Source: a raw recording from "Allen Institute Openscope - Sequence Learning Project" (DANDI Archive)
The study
Head-fixed mice on a running wheel passively watch three 2 s natural movie clips (A, B, C) while two-photon microscopy images four visual cortical areas at two depths each. Random-order sessions come before and after training on the fixed sequence A-B-C. The study asks whether cortical neurons come to predict a learned sequence, and whether this is common to several areas.

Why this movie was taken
It is one recording of many, not chosen for what it shows, from a random-order session with no earlier training on record. Awake male mouse 684475 (101 days, Cux2-CreERT2;Camk2a-tTA;Ai93) expresses GCaMP6f in upper-layer excitatory neurons; it brightens when a cell fires. Area AM (anteromedial visual cortex), 175 µm deep, 7 min into the session. Left: fluorescence. Right: the same field as dF/F against each pixel's median in this clip, 0 to +32%; flickering speckle is noise. The clip runs 0-59.26 s in 142 frames, about 0.42 s apart, each averaging 4 raw frames, so fast timing is blurred. Pixels 1.21 µm. Motion-corrected, smoothed, fixed contrast. Clips or grey screen change every 2 s (grey from 0.7, 18.8, 24.8, 34.8 and 48.8 s). Mean running speed is at most 1 cm/s except at 12-15 s (6) and 54-57 s (3).

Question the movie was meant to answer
Which cells in this field change in fluorescence, when, and does any change relate to the clips, grey screen or running?

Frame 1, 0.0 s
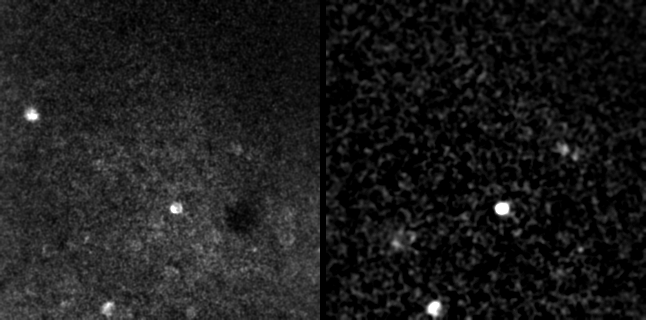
Layer 2/3 of area AM is a sheet of excitatory neurons that receives input from primary visual cortex and other areas, and each cell usually fires in brief, sparse bursts. Spikes open voltage-gated calcium channels, and the calcium that enters binds GCaMP6f and brightens the soma. From other work, the signal rises within tens to hundreds of milliseconds and decays over roughly a second or less, so brightness reports recent firing. The experiment asks whether clips, grey screen or running drive particular cells. In this mouse, with no earlier training on record, responses should reflect untrained processing.

The network is now mostly quiet while the screen is grey, as it has been since 1.3 s before the movie, and the mouse is nearly still. Two neurons, one near the centre and one at the lower edge, stand far above their own medians, so they have probably just fired without a clip on screen, though their onset precedes the movie. A bright cell at the far left shows no dF/F rise: it sits near its usual level, perhaps from strong expression or sustained calcium. Weaker rises in a pair of spots and a diffuse patch could be dimmer cells or neuropil. Faint rings are somata with GCaMP excluded from the nucleus, and the dark gap is probably a blood vessel.

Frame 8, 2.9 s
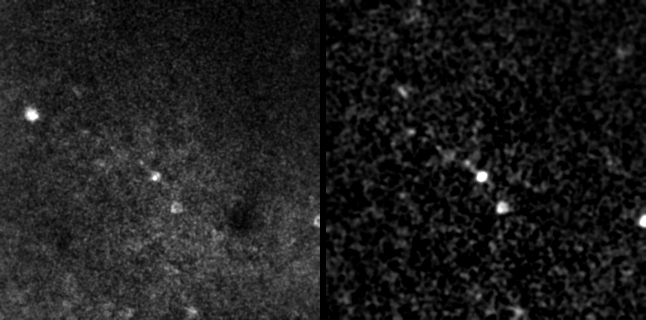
The active set of neurons turns over within a long grey period, which the second grey screen at 0.7 s only extends, and again when clip A starts at about 2.7 s. The lower-edge cell is already fading by 0.4 s, while the brighter of the paired spots, compact enough to be a soma, peaks then; both are near background by 1.7 s. That fits calcium being cleared after their firing stops, with no renewed drive.

The central neuron differs: it dims until 1.3 s, is fully bright again from 1.7 to 2.5 s, and is fading but still raised at 2.9 s. It therefore probably fired a second burst. Grey had then lasted more than 2 s, so neither clip content nor a prompt offset response explains the burst, and spontaneous firing fits better. Thin extensions beside its soma may be dendrites.

At 2.9 s a neuron just above it and one at the right edge are newly bright, and the paired cell's place is taken by faint rises elsewhere. A row of spots leading away from the first may be its dendrite. The timing suits a response to the start of A, but one trial with blurred timing cannot separate that from chance. The mouse is nearly still, so running is an unlikely driver.

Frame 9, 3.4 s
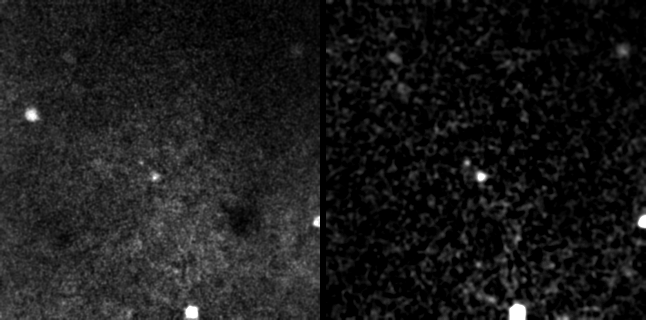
The lower-edge neuron fires strongly about half a second into the clip that began near 2.7 s, which the stimulus record lists as A. Its soma was only modestly raised at 2.9 s and now saturates the dF/F scale, a jump that suggests several spikes close together. This is not the lower-edge cell that was bright at 0 s: that one lies about 100 µm to the side and stays quiet now, so the two events belong to different neurons, one active in grey and one in a clip.

The right-edge neuron stays strongly active, while the neuron just above centre dims slightly, so its firing has probably slowed or stopped. The central neuron falls to background, finishing the decay of its grey-period burst, and the clip has not visibly re-excited it.

Most of the row of spots has vanished, but the one nearest the soma persists with it, which fits a dendrite without proving it. Two dim rises in the upper field may be weakly active or out-of-focus cells. With the mouse nearly still, running is unlikely to explain this staggered, cell-specific activity.

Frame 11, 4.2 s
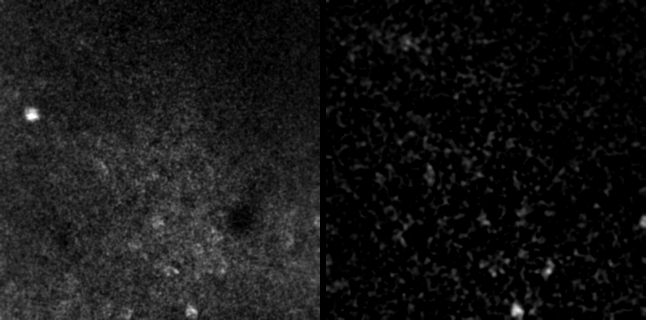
The neurons that fired early in clip A fall quiet before it ends, at about 4.7 s, so their firing was brief rather than sustained for the whole clip. That fits cells driven by a passing feature of the movie, or adaptation and inhibition, but also spontaneous bursts.

The neuron just above centre drops to near background by 3.8 s, and its neighbouring spot goes with it, which strengthens the idea that both belong to one cell. The lower-edge neuron is still saturated at 3.8 s and the right-edge neuron bright; both have only partly decayed by 4.2 s, the lower-edge cell least. Their slower return probably reflects larger calcium loads or a few later spikes.

A weak, curved rise appears in the lower right field at 3.8 s and persists at 4.2 s, perhaps part of a dimmer soma. Inactive somata keep their places and outlines, so these losses are better read as falling calcium than as cells leaving the focal plane. The mouse remains nearly still.

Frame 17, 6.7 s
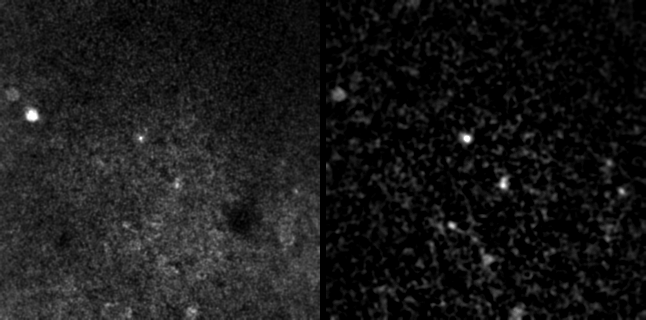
Area AM stays sparse through most of clip C, which starts near 4.7 s, then a new set of neurons becomes active around the switch back to A at about 6.7 s. In between, only a few weak rises appear, lasting one or two samples, so the first part of C drives little here. One is a neuron just above the presumed vessel, moderately raised at 5.5 s.

The lower-edge neuron is near baseline by 5.0 s, stays silent through C, and rises only modestly at 6.7 s. It therefore does not respond to every clip, and a preference for something in A is possible.

A compact spot above centre lights up at 6.3 s and brightens further by 6.7 s, so its onset precedes the switch. Several others, including a small central profile and a broad soma near the left edge, join only at 6.7 s. Late content of C or the onset of A could explain these, but so could coincident spontaneous firing. At about 6 µm across, the spot above centre is too narrow for a soma and is probably a dendrite in cross-section, and a faint thread between two of the others suggests a neurite. Running remains an unlikely driver.

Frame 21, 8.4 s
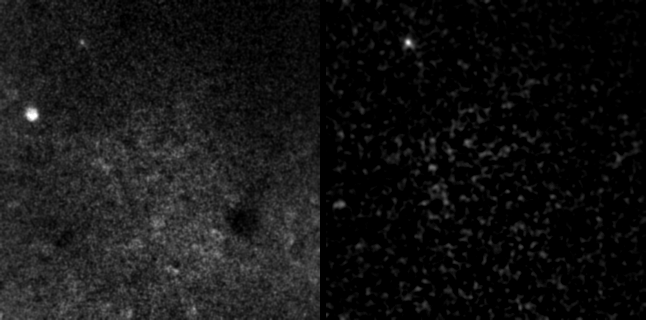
The lower-edge neuron and a right-edge neuron, the one active early in the clip from 2.7 s, fire strongly within about half a second of the switch near 6.7 s. Both are strongly bright at 7.1 s. The right-edge cell fades by 8.0 s, while the lower-edge cell stays bright at 7.6 s and reaches background by 8.4 s, probably because of a larger calcium load or later spikes.

The stimulus record lists both of these clips as A and the one between as C. Pairing of the two cells in A, but not in C, fits a shared preference for A's early content, though two episodes could still be chance. The neuron just above centre, which joined them in the first A, stays quiet in this one.

The group around the 6.7 s switch is mostly at background by 7.1 s. Inactive somata do not move or blur at that moment, so brief firing that ended with clip C is a better reading than a momentary focus shift. At 8.4 s, late in the clip, a small spot in the upper field lights up; at about 6 µm it is probably a dendrite. The mouse remains nearly still.

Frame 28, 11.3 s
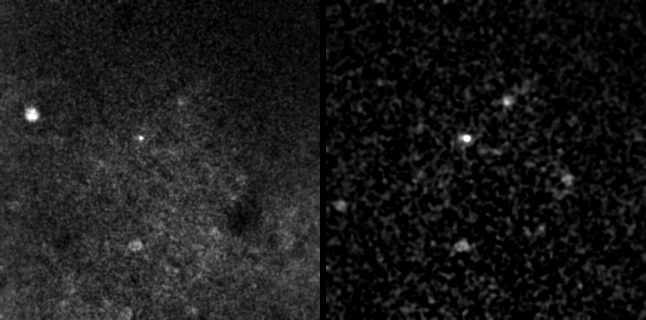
The lower-edge neuron fires again about half a second into the next clip, which began near 8.8 s and is A repeated, with its right-edge partner, this time weaker. Both are active at 9.2 s and nearly at background by 10.1 s, and neither has risen by 11.3 s, a similar time into clip C. This third pairing in a third A strengthens the case for drive by that clip. The profile just above centre fires with them again and is first: it is bright at 8.8 s, when the pair is still silent.

A neuron in the lower centre behaves differently. It saturates dF/F by 10.5 s, just before the switch to C at 10.8 s, stays bright at 10.9 s, and then falls to a faint ring, its nucleus dark. Late-clip content or spontaneous firing therefore explains its onset better than the new clip. A lower left-edge cell follows the same course, and it was also active at 8.8 s, as the previous A ended, so late A content may drive it. After the switch, an upper-central, soma-sized profile saturates at 10.9 s, and the narrow spot above centre is active again at 11.3 s; both may be driven by C. The mouse has not yet begun its running bout.

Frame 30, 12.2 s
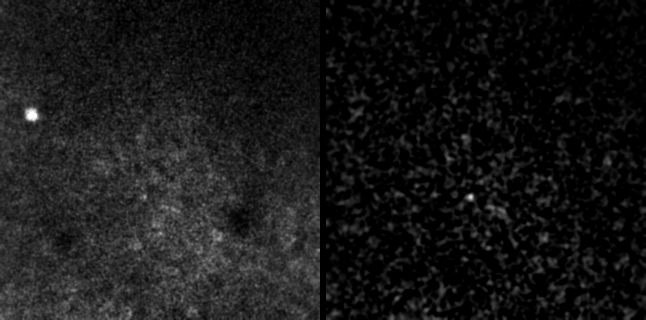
Activity in AM subsides through the middle of clip C, with no neuron joining strongly. The lower-centre neuron finishes its decay, from a weak ring at 11.8 s to background at 12.2 s, so its calcium is being cleared without renewed firing. The lower-edge neuron stays silent well past the half-second point at which it fired in all three A clips, strengthening the case that it does not respond to every clip.

The small spot above centre stays bright at 11.8 s, then nearly vanishes by 12.2 s. It is much narrower than the ring-shaped somata, so it is probably a dendrite in cross-section, where calcium clears quickly. The same spot was active in the earlier C, though later in that clip, so its timing is not fixed. A new, weaker spot near the centre, with a faint curved streak beside it, may be another neurite.

Running begins at about 12 s, but no broad brightening accompanies it yet, and the field shows no displacement that could account for these changes.

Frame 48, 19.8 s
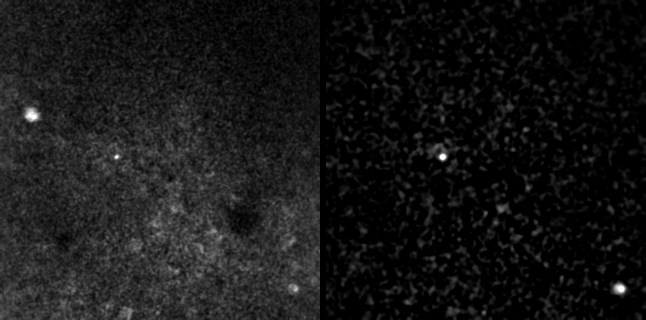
Area AM stays sparse through the run, with no general brightening from 12 to 15 s, so this slow bout does not broadly excite these cells. In other work, activity in AM falls on average with running speed during visual stimulation (PMC8967903). The lower-edge and right-edge neurons fire together a fourth time, in a fourth A clip, due near 12.8 s. The right-edge cell leads at 13.0 s, along with the profile just above centre, and the lower-edge cell follows at 13.4 s. Three pairings came while the mouse was nearly still, so running is not required. Both are silent in the two B clips that follow, from 14.8 and 16.8 s.

The lower left-edge neuron, active as the two previous A clips ended, is active again from 14.7 s, which supports late A content as its drive. A corner neuron fires about a second into each B (16.0 and 18.1 s), a first hint of a B response.

A lower-right neuron fires just after the first B begins (15.1 s) and again, more strongly, from 18.9 s as the screen turns grey. A tiny spot, about 6 µm and probably a dendrite, is bright from 17.2 to 18.1 s in B, dips, and brightens again in grey at 19.3 s. Its second rise could be an offset response or spontaneous.

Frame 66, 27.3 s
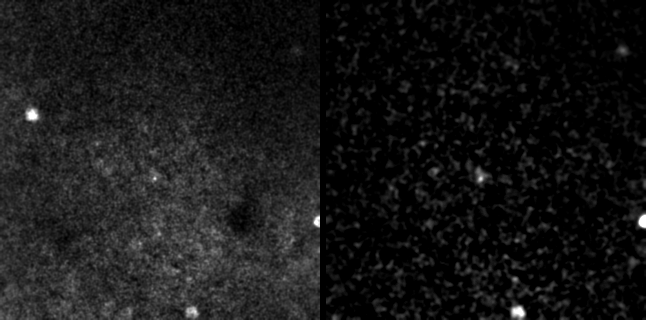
The lower-edge and right-edge neurons fire strongly together at 27.3 s, about half a second into clip A, which follows grey at about 26.8 s. The right-edge cell leads: it is already bright at 26.9 s, with the profile just above centre, while the lower-edge cell is still dark. This fifth pairing comes straight after grey with the mouse nearly still, so neither running nor a preceding clip is needed. Both are silent throughout the B clips from 20.8 and 22.8 s, which strengthens selectivity for A's early content over a general onset response.

The grey-period activity at 19.8 s does not last: the lower-right neuron and tiny spot are at background by 21.0 s. An upper left-edge neuron, not the one that followed the end of A, saturates dF/F at 22.7 and 24.8 s, as each B clip ends, having risen weakly at the end of the B before them. Late B content, or its offset, may drive it. The corner neuron is active again at 23.5-24.0 s, about a second into the second B.

In grey, a ring-shaped soma in the lower field saturates at 26.5 s, just before the clip, so activity does not need a clip. The profile above centre was also weakly active at 23.5 s in B, so its preference for A is not exclusive.

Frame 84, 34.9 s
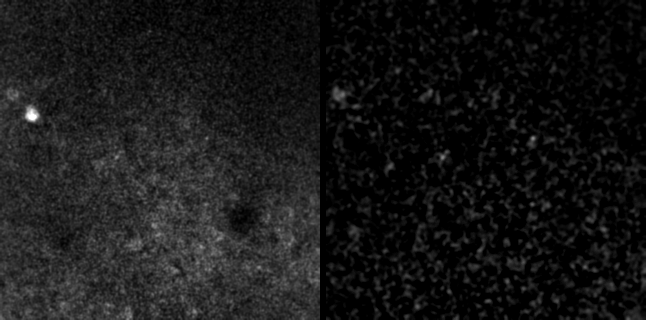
The upper left-edge neuron and the corner neuron now carry the activity, while the lower-edge and right-edge pair falls silent. The pair is at background by 28.6 s and stays there through all three B clips that follow, from 28.8, 30.8 and 32.8 s, with every sample visible. A response to every clip is therefore excluded.

The upper left-edge neuron is quiet at 29.8 s, rises by 30.7 s as the first B ends, saturates dF/F as a ring-shaped soma at 31.1 s, and is back at background by 32.4 s. Weaker rises follow at 32.8 and 34.9 s, around the ends of the next two Bs. It was quiet at the 28.8 s switch, when A ended, so late B content explains it better than a change of picture as such, although an offset response specific to B is not excluded.

The corner neuron, a partly visible soma, fires in the middle of each B: at 29.4-30.3 s, most strongly at 31.5-32.4 s, and weakly at 34.0 s. B therefore seems to recruit different cells in its middle and at its end, as expected if neurons in visual cortex fire in short episodes at particular moments of a movie (PMC8397750). With the mouse nearly still, running is an unlikely driver.

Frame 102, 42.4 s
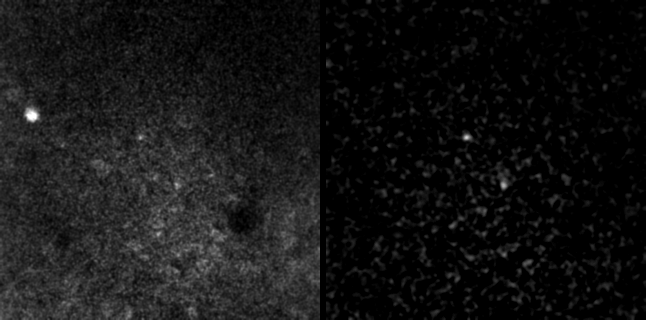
The lower-edge and right-edge neurons become active together again in clip A, which follows grey at 36.8 s. The right-edge cell and the profile just above centre lead at 37.0 s, and the lower-edge cell follows at 37.4 s. In this sixth pairing the right-edge cell is near saturation while the lower-edge cell rises only moderately and is already past its peak by 37.8 s, so their gains vary separately even if they share an input. By 38.7 s the right-edge cell is at background and the lower-edge cell nearly so. Both stay silent through the next two clips, B and then C, which again fits selective drive by A.

During grey, the tiny spot seen in the grey period from 18.8 s is active again: faint at 34.9 s, bright from 35.7 to 37.0 s, then weak at 37.4 s. It is probably a dendrite in cross-section, active spontaneously or after clip offset; a second grey episode makes a link to grey a little more likely. The upper left-edge neuron's weak rise ends by 35.3 s.

AM is almost silent at 39.9 and 41.2 s, so clips alone need not recruit visible activity here. At 42.4 s, late in C, two small profiles brighten; they were also active around the end of the first C. The mouse is nearly still.

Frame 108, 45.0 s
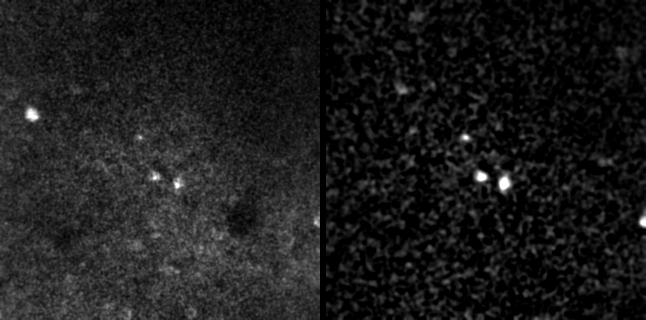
Brief, cell-specific firing continues in AM without recruiting the lower-edge and right-edge pair in clip C from about 42.8 s. Every sample of that clip is visible here and neither neuron rises, so this silence supports their selectivity.

A different neuron, a small ring-shaped soma just above the presumed vessel, saturates dF/F at 43.7 s, about 0.9 s into the clip. It is weak by 44.1 s and at background by 44.6 s, which fits a short burst followed by calcium clearance. It also rose, more weakly, about 0.5-0.8 s into the C clips at 4.7 and 10.8 s, so it may prefer early C.

The two small profiles behave differently. The central one peaks at 42.9 s, as one C gives way to the next, and is nearly gone by 43.3 s; both are bright again at 44.6 s, before the 44.8 s switch, so that onset cannot be caused by the new clip. The central one has now been active at the end of all four C clips so far, so late C content is its likeliest drive. At 45.0 s, as A begins, the profile just above centre and the right-edge neuron join abruptly, without the lower-edge cell. This is the order seen at other A onsets, and inactive somata stay in place, so firing explains it better than a focus shift. Running remains an unlikely driver.

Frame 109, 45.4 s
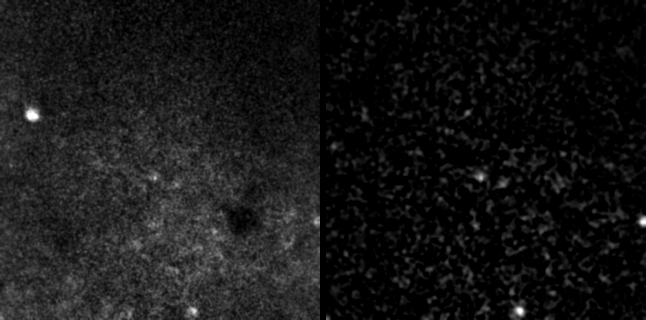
The lower-edge neuron now joins the right-edge neuron about 0.6 s into the A clip that began near 44.8 s, making a seventh pairing. The lower-edge soma was a faint ring without a dF/F rise at 45.0 s and is now bright, while the right-edge profile stays bright. The right-edge cell therefore led by roughly one sample, as it did at 13.0, 26.9 and 37.0 s, so the two may follow slightly different early features of A, or differ in input strength. After the pair's silence in the fully sampled C clip before it, this again favours selective drive. All seven pairings so far fall in A, and no A has passed without one.

The two central profiles drop from saturation to weaker patches, and their small neighbour is lost, within one sample. They belong to different moments: one was already active late in C and is switching off, while the other fired at the start of A and is fading, as in earlier A clips. Falls this steep also occur elsewhere in the field, so brief firing followed by fast calcium clearance accounts for them. The mouse is nearly still.

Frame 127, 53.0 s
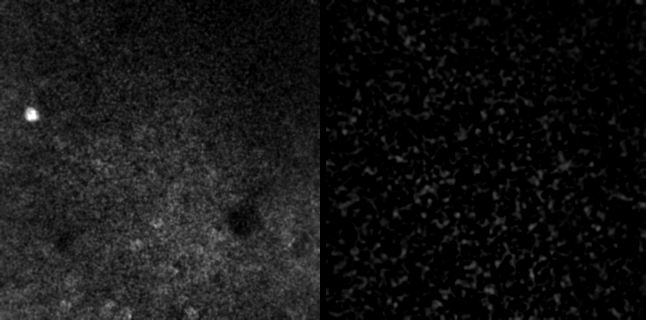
The lower-edge and right-edge neurons go through another full cycle of firing and recovery. Both are at background by 46.7 s, late in A, and stay silent through the whole B clip from 46.8 s. They are then strongly active together at 51.3 s, about half a second into the A that follows grey at about 50.8 s. The right-edge cell is down by 52.1 s, the lower-edge cell slightly later, and both are silent by 53.0 s. This is the eighth pairing, with the mouse still nearly still.

Four of the eight pairings follow grey, so a response to visual onset after a blank could contribute alongside clip content. It cannot explain the four that follow another clip directly. B brings back its own cells: the corner neuron at 47.9 s and, more weakly, the upper left-edge neuron at 48.8 s.

During grey, the lower-edge cell that was active at 0 s fires strongly at 49.6 s, and calcium lights thin dendrites around its soma, as expected when spikes spread back into them. The tiny, probably dendritic spot is also active, from 49.6 to 50.4 s, its third grey period. So some activity needs no clip on screen, whether spontaneous or after offset. A lower-central soma saturates once, at 52.1 s late in A, and shows no comparable response in other A clips.

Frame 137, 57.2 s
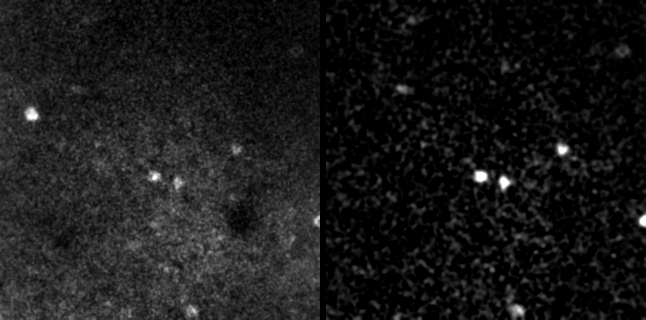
The lower-edge and right-edge neurons fire together for a ninth time, at 57.2 s, about 0.4 s into the A clip due near 56.8 s. The right-edge cell is near saturation while the lower-edge cell is only partly risen. Neither is raised in any sample of the two preceding clips, both C. This pairing directly follows another clip, so the case for selectivity for early A strengthens.

The small central profile follows C again. It rises clearly by 54.2 s, is near saturation at 54.6-55.1 s as the first C ends, decays to a weak patch by 56.3 s, and saturates again at 56.7 s as the second C ends. With this it has been active at the end of all six C clips shown, mostly with the mouse still, so late C content explains it better than the slow running. The central neuron that fired in grey at the start of the movie is weakly active just below it at 55.5 s.

At 57.2 s the profile just above centre joins with the start of A, beside the fading late-C profile; the spot above the presumed vessel had already risen at 56.7 s. Their synchrony is therefore an overlap of successive responses. Inactive structure stays in place, so nothing points to a focus shift with movement. No broad locomotor excitation appears.

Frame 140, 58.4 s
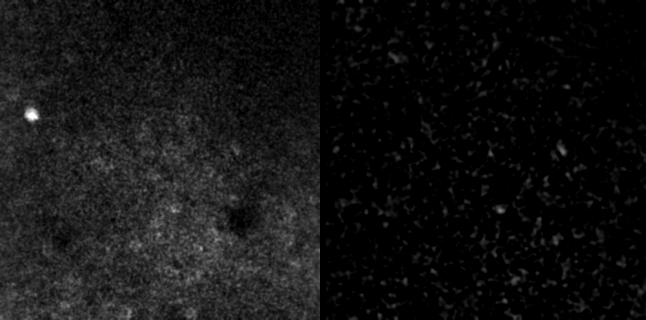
The pair's ninth response ends well before the clip does, and its order is clear: the right-edge neuron leads and the lower-edge neuron follows. The right-edge cell is already fading at 57.6 s, when the lower-edge cell reaches its peak, about 0.8 s into the clip. The right-edge cell is at background by 58.0 s and the lower-edge cell by 58.4 s, so calcium is cleared without renewed drive. This repeats the lead seen at 45.0 s and fits successive features of clip A. The lower-edge cell was still rising at 57.2 s, unlike at 37.4 s, when it had reached a low peak; here timing explains the difference between the two cells, there weaker firing did.

The late-C central profile nearly vanishes within one sample, as it did after the C that ended at 44.8 s, so its response ends with that clip. The profile just above centre and the one above the presumed vessel fade over two or three samples, which fits slower calcium decay or a few later spikes. A ring-shaped soma above centre is active only at 57.6 s. AM is almost silent by 58.4 s.

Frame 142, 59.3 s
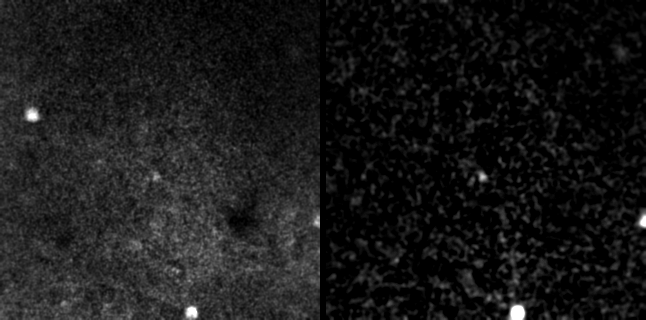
The lower-edge and right-edge neurons fire together for a tenth time, about half a second into the A clip due near 58.8 s. At 58.8 s the lower-edge cell is at background and the right-edge cell slightly raised, and both are strongly bright at 59.3 s, so each probably fired several spikes in between. The right-edge cell again seems to start first.

The pair also fired in the preceding clip, as it did in the consecutive clips from 6.7 and 8.8 s; in both cases the stimulus record shows A played twice in a row. All ten A clips in the movie have now evoked the pair, and no B, C or grey period has. Six of the ten follow another clip directly, and the slow running is over, so early content of A is the best explanation.

The small profile just above centre rises at 58.8 s, ahead of the pair, and persists at 59.3 s, as at most A onsets; it may be a small soma or a cut through a larger one. The other weak spots are gone, so AM ends the movie as it began, with very few cells active.

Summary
Layer 2/3 excitatory neurons in AM integrate visual input and usually fire in short bursts; GCaMP6f reports the resulting calcium, so a soma brightens quickly and fades within about a second. Most cells stayed dark, although in this mouse line one or two spikes often escape detection in wide fields (PMC8060029). A few cells took turns, and several kept to one clip. A lower-edge and a right-edge neuron fired together early in all ten A clips (near 3.4, 7.1, 9.2, 13.4, 27.3, 37.4, 45.4, 51.3, 57.2 and 59.3 s).

A corner neuron fired in the middle of seven of nine B clips (16.0, 31.9, 47.9 s), and an upper left-edge neuron around the end of seven of nine (22.7, 24.8, 31.1 s). A small central profile was active at the end of all six C clips (6.7, 12.6, 42.9, 44.6, 54.6, 56.7 s). Others were less tied to clips: a central cell in grey (0-2.5 s), a lower-centre cell (10.5 s), and a second lower-edge cell, about 100 µm from the paired one, active in grey at 0 and 49.6 s.

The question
The movie answers much of this. The pair responds to A: ten of ten A clips, none of nine B, six C or five grey periods, after grey four times and directly after another clip six times. Different cells mark the middle and end of B and the end of C, as expected if visual neurons fire in brief episodes at particular movie moments (PMC8397750). For cells active as a clip ends, offset could also contribute. Some grey-period activity (1.7, 26.5, 49.6 s) is probably spontaneous; a tiny dendrite-like spot was active in three of five grey periods (19.3, 36.1, 50.0 s) but also in one B. Neither running bout brought broad brightening, but two short, slow bouts cannot exclude weak modulation; other work finds that AM activity falls on average with running (PMC8967903). A faint field-wide rise after clip onsets is as large over the vessel, so it may be stray screen light. Prediction cannot be judged in this untrained, random-order session.

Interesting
1. A responses run in order: a profile just above centre (nine of ten A clips), then the right-edge neuron, then the lower-edge neuron about 0.2 s later. They could encode successive features of A, or differ in input strength or calcium kinetics. I am fairly sure of the order. Unaveraged frames aligned to clip onset, and A played from different starting points, would test it.

2. A very faint upper-right profile rises in all ten A clips, and a row of spots beyond the above-centre profile in most. They may share the pair's input or be one cell's dendrite. I am confident of the timing, not of the anatomy. A z-stack and noise correlations across the session would help. Field position and inactive somata were stable, so focus shifts are an unlikely cause.

3. The constantly bright left cell looks filled, without the dark nucleus of its neighbours. Nuclear filling can accompany GCaMP toxicity (PMC9699699); it could also be tonically active. I am unsure, since its centre is saturated here. Unsaturated imaging, a nuclear marker and targeted recording would distinguish these.

